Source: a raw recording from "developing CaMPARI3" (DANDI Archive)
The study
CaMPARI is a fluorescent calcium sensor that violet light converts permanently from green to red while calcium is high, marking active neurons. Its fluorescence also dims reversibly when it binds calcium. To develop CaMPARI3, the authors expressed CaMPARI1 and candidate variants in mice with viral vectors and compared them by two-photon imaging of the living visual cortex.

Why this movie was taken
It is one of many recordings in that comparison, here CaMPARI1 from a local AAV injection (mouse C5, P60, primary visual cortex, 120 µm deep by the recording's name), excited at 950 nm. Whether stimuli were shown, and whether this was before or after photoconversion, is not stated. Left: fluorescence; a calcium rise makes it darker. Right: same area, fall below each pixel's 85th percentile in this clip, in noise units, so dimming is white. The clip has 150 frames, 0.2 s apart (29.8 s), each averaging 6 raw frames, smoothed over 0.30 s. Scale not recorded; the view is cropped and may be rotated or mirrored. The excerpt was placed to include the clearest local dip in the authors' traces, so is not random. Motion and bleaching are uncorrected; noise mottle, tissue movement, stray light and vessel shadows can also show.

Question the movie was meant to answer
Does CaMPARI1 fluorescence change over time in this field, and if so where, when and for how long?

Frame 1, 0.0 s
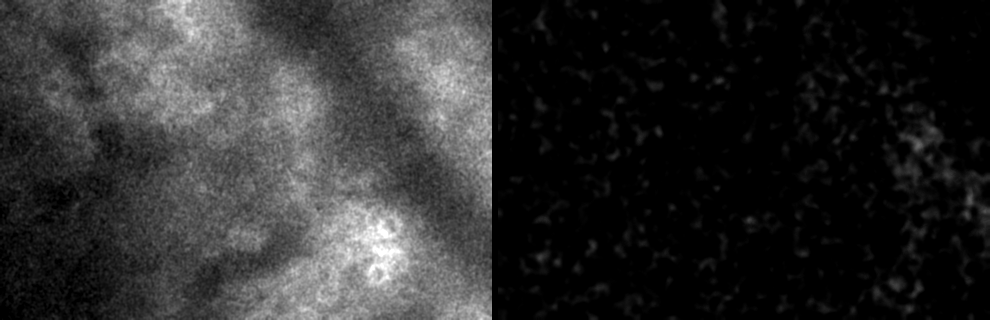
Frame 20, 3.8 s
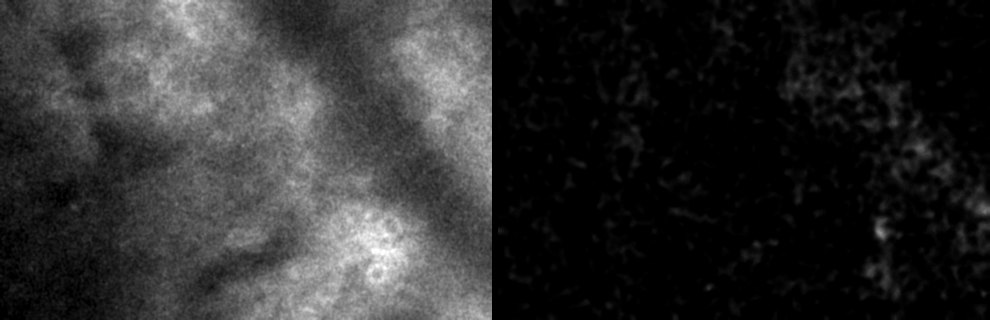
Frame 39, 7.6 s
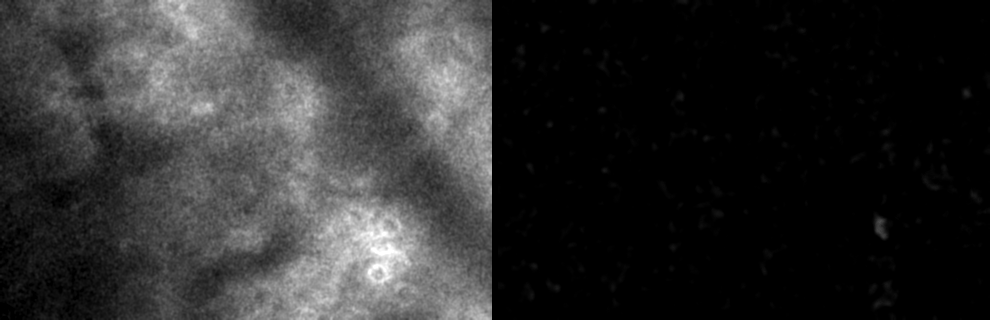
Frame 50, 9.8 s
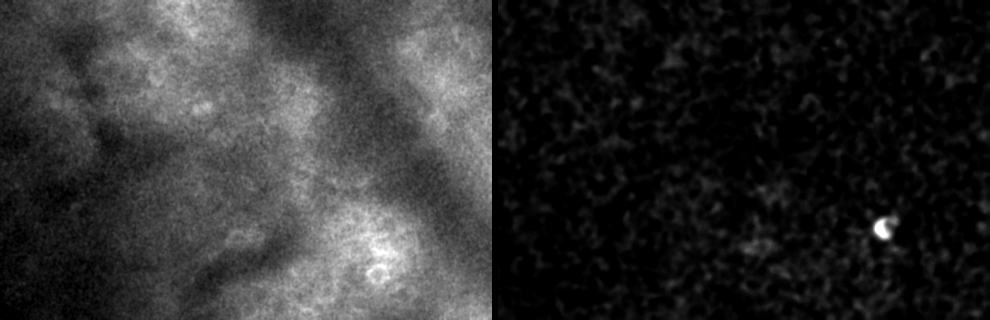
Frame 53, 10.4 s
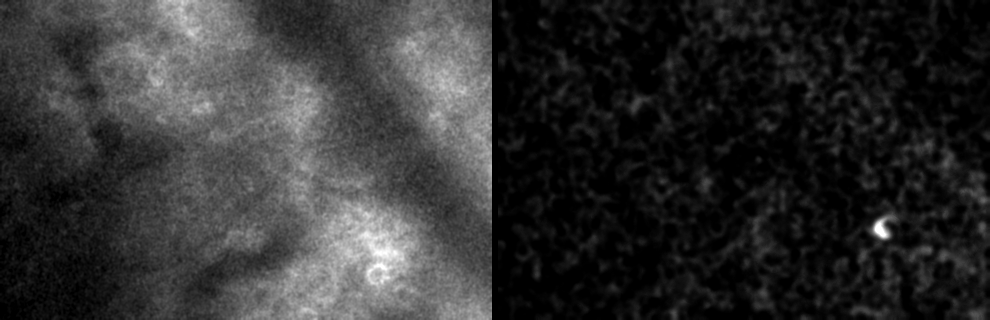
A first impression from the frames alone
The neuron's dim epochs fall roughly in antiphase with a slow vessel-band cycle of about 13 s. The notes treat the separate time courses of neuron and vessel as evidence against shared movement. Seen across the whole clip, they look linked. The vessel-band deficit is present at about 0 to 4 s, 11 to 16.5 s and 22.6 s to the end, and nearly absent around 6 to 9 s and 18 to 22 s. The neuron is dim at about 2.4 to 12 s, 15.4 to 22 s and from 28.4 s. Its dim epochs therefore begin near the band's darkest times, about 13 s apart (2.4, 15.4, 28.4 s), and end as the band deficit returns. A depth cycle could brighten the band while moving this cell out of section, which would weaken the calcium reading. Alternatively, infraslow arousal or vasomotor rhythms near 0.1 Hz, known from other work, could pace both tissue movement and firing. The steep change at 8.4 to 9.0 s, and its onset while the band stays bright, are not explained by a slow cycle alone. Only about two cycles are visible.

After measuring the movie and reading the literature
Neuron dimming and vessel rhythm: link unproven
In one 30-second clip of mouse visual cortex, a large vessel band brightened twice, 13 seconds apart, while one nearby neuron dimmed six times; the neuron tended to be dim when the band was bright, but two cycles are too few to tell this from chance.

No available test decides what links this neuron to the vessel, and the one phase test possible on two cycles falls short (p 0.07-0.34). The full 321-s recording, a depth stack, an inert fluorophore and behavioural records are missing.

The vessel cycle itself is real in this one movie. The band is the dominant slow signal, bright at 8.6 and 21.6 s and dark near 1.8, 15 and 28 s. When bright it is about 9% narrower (r -0.91), and the field slides sideways with it by up to 1.7 px (r 0.94). Compared with the same field 20 um shallower, the bright phase looks slightly deeper, though the match is modest (r -0.54, -0.26 after high-pass). Calibre change and depth movement cannot be separated. Vessel-linked brightness is known from inert GFP (PMC12119086), and vessels serve as markers of axial motion (PMC7318612).

The neuron's dimming is local: 20% below its surround, against at most 8% in 39 control rings. The measured movement state does not fix it. Three of its six falls, the largest, keep their size after removing band and drift. In 544 matched frame pairs the ring differs as much as in unmatched ones, while its neighbour becomes similar. Against this, the three smaller falls shrink by about a third, and the dim ring nearly blends into background, so some depth movement probably contributes. Calcium dimming of CaMPARI1 in V1 is documented (PMC9871923) but is inferred here.

The reader's sign is right: the ring is dim in 65% of band-bright and 23% of band-dark frames, with surround-normalised r of -0.44, or -0.54 when edge frames are trimmed (p 0.07-0.09). Yet one large fall starts at the band's maximum, six falls together show no preferred phase (p 0.58), and only one of two recoveries fits. None of 35 spots in five other movies shows significant antiphase; nine correlate positively. That comparison is weak, because those vessels vary less.

Could handling of the data have made it? The excerpt was placed on a clear dip, which guarantees dips but not their phase. The 0.3-s smoothing and six-frame averaging cannot create a 13-s cycle. A 30-s window can easily create an apparent phase relation between two slow signals, and the right panel's per-pixel 85th-percentile baseline exaggerates contrast between epochs. The last dip runs into the clip's end.

So a familiar vessel-linked cycle overlaps one neuron's dips. A modest movement contribution is likely and a shared rhythm remains possible, unproven. Low interest.

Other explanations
1. Depth cycle carries this cell out of section: about 12% as main cause, likelier as a minor contributor to the smaller falls. For: x drift and band are locked, the depth map agrees in sign, contrast is lost when dim, and neighbouring cells can change in opposite directions. Against: three of six falls are unchanged by regression, and matched states fail. No z-stack is available.

2. Shared infraslow arousal or vasomotor rhythm pacing both: about 10%. For: right sign, r down to -0.54 (p 0.07), onsets near minima, ring/surround autocorrelation bump at 11-12 s (0.30). Against: one large fall at the opposite phase, six falls p 0.58, 0 of 35 spots elsewhere. No state record.

3. Neurovascular coupling (activity widening the vessel): <3%. At zero lag the neuron is dim when the vessel is NARROW (r width-ring +0.52). A delayed response is untestable in two cycles; the +11 s lag result cannot be excluded.

4. Vessel shadow on the neuron: about 2%. Wrong sign; the surround and ring 2 darken with the band.

5. Stimulus pacing of the neuron. 9640 frames at 30 Hz is close to 40 trials of 8 s, a protocol used in PMC9871923 (inference). 64 falls pooled over six movies show no first-harmonic lock at 8, 12, 13 or 16 s (p 0.89, 0.37, 0.19, 0.84). The 8-s histogram looks two-peaked, which I did not test; cells' preferred directions and stimulus timing are unknown.

6. Noise, bleaching or saturation: rejected for ring and band size (39 control rings; 0.05% saturated; both recover).

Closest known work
Nearest: PMC12119086 (passages opened), two-photon GFP imaging in mouse cortex. Same: calcium-independent fluorescence varies with vessel cross-section, fluorescence inside a vessel is a calibre proxy (brighter when constricted), and tissue near vessels deforms. Differs: inert GFP and stimulus/locomotion triggers. Left as new here: only the possible phase relation of one CaMPARI neuron to a 13-s cycle, which is not established.

PMC7318612 (passages opened): z-motion artefacts corrected with vessels as anatomical marker. Same problem and the missing control; differs in using synaptic boutons, locomotion and a red dye.

PMC9871923 (passages opened): CaMPARI1 at 950 nm, 30 Hz in lightly anaesthetised V1 dims in single cells during gratings (median peak about -0.105). Same readout; no vessel analysis in the passages read.

PMC11023696, PMC12361817 (abstracts only): vasomotion at 0.25 Hz from vessel shadow, and at 0.05-0.25 Hz in awake mice. PMC7758068 (abstract only): arousal state and haemodynamics.

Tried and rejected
Lag search (r about -0.8 at 11 s, p 0.002 raw and 0.04 normalised): reported but not relied on; two cycles, short overlap, and the ring's raw power is at 30, 10 and 6 s rather than the band's 15-s bin. Rigid registration removed neither signal; the drift estimator recovered 1.3/-0.7 px as 1.23/-0.67. Regression on band, x, y and squares: ring 9% raw, 26% normalised, neither beyond circular shifts; ring 2, the positive control, 68% and 62% (p 0.00). Edge trimming strengthened the antiphase to -0.54 but not to p<0.05. Stimulus-period lock not found. The first registration script failed on a library argument and was replaced.

